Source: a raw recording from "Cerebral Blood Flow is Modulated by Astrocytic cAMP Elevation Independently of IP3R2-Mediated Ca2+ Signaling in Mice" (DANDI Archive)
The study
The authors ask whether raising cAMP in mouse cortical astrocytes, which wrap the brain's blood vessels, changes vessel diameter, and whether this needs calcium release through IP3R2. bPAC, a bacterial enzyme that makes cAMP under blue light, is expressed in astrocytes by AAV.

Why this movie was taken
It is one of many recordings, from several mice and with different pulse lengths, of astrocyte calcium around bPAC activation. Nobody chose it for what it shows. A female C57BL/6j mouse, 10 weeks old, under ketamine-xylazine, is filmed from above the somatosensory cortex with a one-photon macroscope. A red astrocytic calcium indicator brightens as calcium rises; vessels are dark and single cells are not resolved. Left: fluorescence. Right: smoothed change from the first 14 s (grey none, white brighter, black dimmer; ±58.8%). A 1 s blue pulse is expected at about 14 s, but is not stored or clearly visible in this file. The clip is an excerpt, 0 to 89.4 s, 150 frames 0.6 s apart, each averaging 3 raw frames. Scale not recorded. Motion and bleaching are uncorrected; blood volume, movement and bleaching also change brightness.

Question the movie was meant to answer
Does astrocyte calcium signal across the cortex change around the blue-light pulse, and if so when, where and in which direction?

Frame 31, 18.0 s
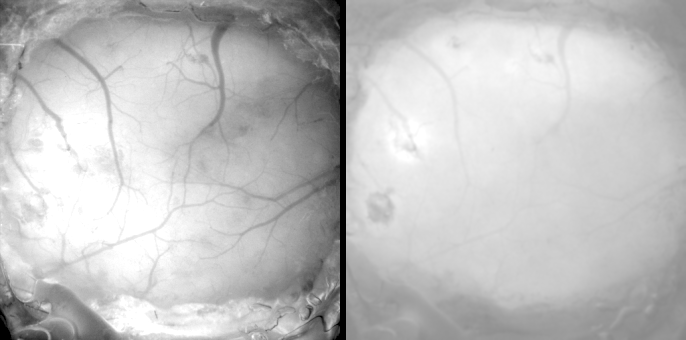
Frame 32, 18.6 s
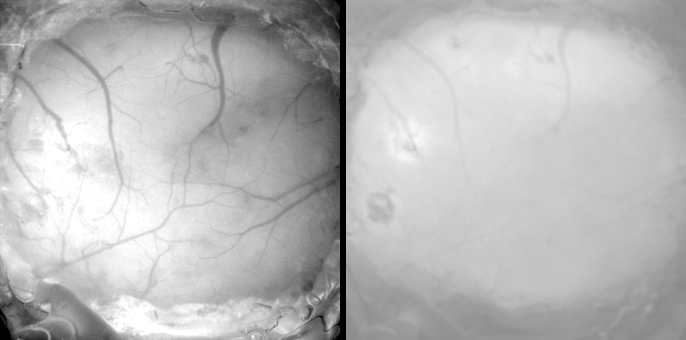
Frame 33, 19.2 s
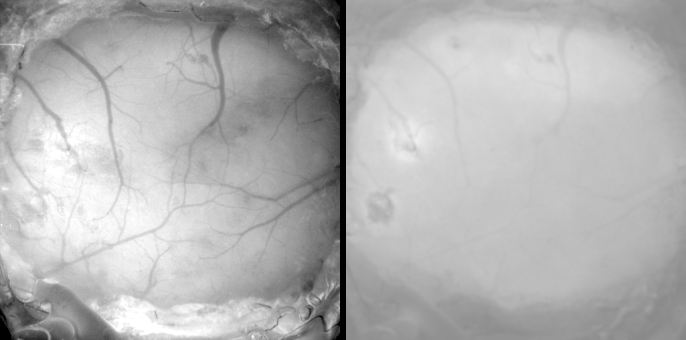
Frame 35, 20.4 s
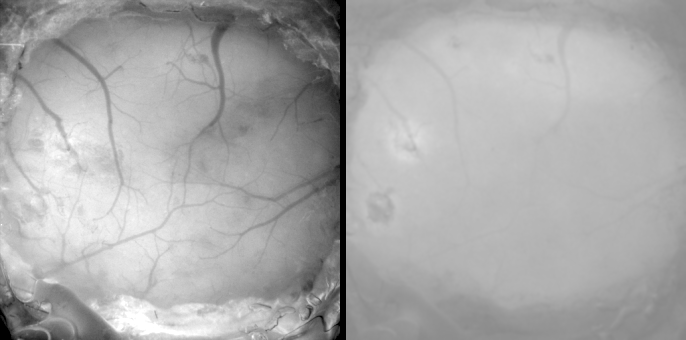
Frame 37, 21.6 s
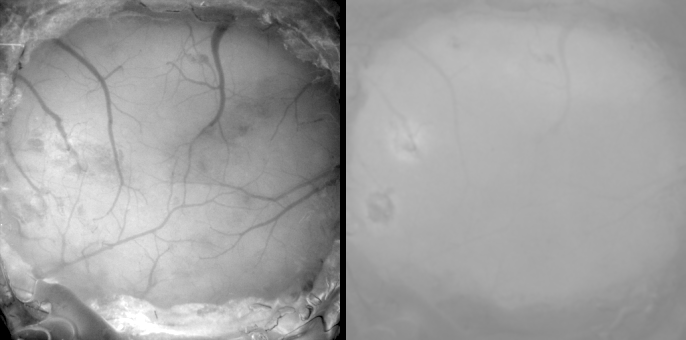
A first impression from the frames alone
A halo of strongest astrocyte response surrounds what looks like a damaged or diving vessel end. Seen: as the map comes off its ceiling (17.4-18.0 s), a compact halo around the trunk end is left brightest. It stays ahead to 24.6 s and then dims with its neighbours. The trunk end and a few fine branches lie inside it as dark lines. Resting fluorescence there is not dim, so a small baseline is not an obvious cause. At 15.6 s the halo was not distinctly leading, so its extra gain was added late, under clipping. Inference: astrocytes here may be reactive, carry more indicator or bPAC near an injection track, or have larger stores or endfeet around a penetrating vessel. Established: injury changes astrocyte calcium signalling and gene expression, and AAV expression is usually densest near the injection.

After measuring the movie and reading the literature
One cortical spot responds strongly in one recording
After a blue-light pulse, a small round patch of cortex near a vessel end stayed about 18% brighter than its surroundings in one of three recordings of the same mouse, and was weak or ordinary in the other two, for a reason that these movies cannot identify.

What cannot be tested comes first. These movies carry no histology, injection map, recording order or animal without the light-driven enzyme, and the peak is clipped. Neither injury nor mechanism can be shown.

The halo itself is real, in one of three recordings of this field. In frames 33-38 the disc rose 35.3% against 29.8% around it, a ratio of 1.18; 701 overlapping other places reached at most 1.076. Resting brightness was nearly equal and the absolute rise was larger too. The left panel agrees once unclipped. The extra tests asked for rule out movement, at most 0.05 pixel, and a camera offset. Smoothing can blur a spot but would not brighten it in one recording and not in another; averaging three raw frames hides events faster than 0.6 s; the excerpt leaves out what happened before and after. The microscope sums light over depth, so depth and cell type are unknown.

The same mouse, filmed twice more, gives the informative result. At the same pixels the ratios were 1.05 after a 0.2 s pulse and 1.00 after a 1 s pulse. These changes, 1.125- and 1.185-fold, exceed those at all 689 other places, whose maxima were 1.04 and 1.08. A permanent feature or pulse length therefore cannot explain the halo alone. The vessel end looked alike each time, which weakens damage as a sufficient cause. The weaker recording does show a small growing excess, so the spot may be predisposed.

Among three recordings from other subject ids, two with matching vessels show a bright crescent beside a dark mark and one shows none. The crescent also changes between recordings, 1.147-fold against a null maximum of 1.08. Against this, neither crescent ratio exceeds the highest place in its own field, and it lies on raised resting brightness, unlike the halo. So recording-dependence is seen in two of two matched sets, probably two animals.

My reading, inferred, is a locally more responsive patch whose gain depends on tissue or preparation state. Light delivery, skull or depth optics and blood volume remain open. That the excess changes with time is only weak evidence against optics.

Only the archive record was readable; the paper was not found. The nearest opened paper reports reduced evoked calcium near fresh microhaemorrhages, the opposite sign. A raised, recording-dependent response to light-driven cAMP is what remains new, at moderate interest.

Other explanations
1. Fixed difference only (more indicator or bPAC, stores, endfeet): predicts a constant halo; against, 1.18, 1.05, 1.00. Still possible as a contributor. 7% alone. 2. Pulse length: 1.18 and 1.00 both follow 1 s pulses. 3%. 3. Blue-light delivery: the early flash shows no disc (10.4 against 10.4), but the broad response pattern shifted between recordings, and it could interact with a local difference. 12%. 4. Skull, fluid or depth-mix optics: F0 core/ring hardly changes here (1.018, 1.026, 1.020), against it; but a nearby mark's F0 did change and in the second set F0 core/ring rose 1.046 to 1.072. 15%. 5. Blood volume: not separable in one colour. 10%. 6. Movement: excluded as the main cause. Under 1%. 7. Camera offset: excluded for offsets up to 3500 units. Under 1%. 8. Outward calcium wave: no front in unclipped frames; 16-17 s is clipped and untested. 3%.

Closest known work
Nearest opened: PMC3665593 (excerpts): stimulus-evoked neuronal and astrocyte calcium falls to about half within 150 um of a fresh microhaemorrhage and largely recovers by one day. Same: evoked calcium changes locally around vessel damage and varies over time. Differs: opposite sign, acute, sensory stimulus; damage is not established here. PMC10944330 (excerpts): GFAP rises near AAV injections in proportion to transgene expression; no calcium, neuronal promoter. PMC10487464 (excerpts): optogenetic astrocyte Gq and vessels, thinned skull; no hot spot in the excerpts; notes blue light may itself affect blood flow. PMC387267, PMC4804173 (abstracts only): astrocyte surges in vivo, no focal gain mentioned. Left as new: a raised, recording-dependent local response to light-driven cAMP, not found in ten searches (the last blocked).

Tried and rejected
Rejected: low F0, camera offset, movement, display clipping after frame 32, pulse length, much slower decay, spread in unclipped frames. An earlier shift of 0.5 px at frame 33 came from clamping intensities and is replaced by a check. Against the reading: an automatic spot finder also scored window-edge places in the two sibling recordings at 0.12-0.20, as high as the halo's 0.20, so the finder alone is not evidence; rec_16130051 has a weak, similarly growing excess (0.97 at frame 27 to 1.05), so 'absent' fits only rec_16130049. My hand-drawn ellipse in rec_16129994 gave 1.36-1.43, more than the circle's 1.30. Stronger spots went with higher whole-field F0 in both sets: two sets, order unknown, no rule. Edge pixels step up about 10% at frame 25, so light leak probably is present about 14 s. First script failed.

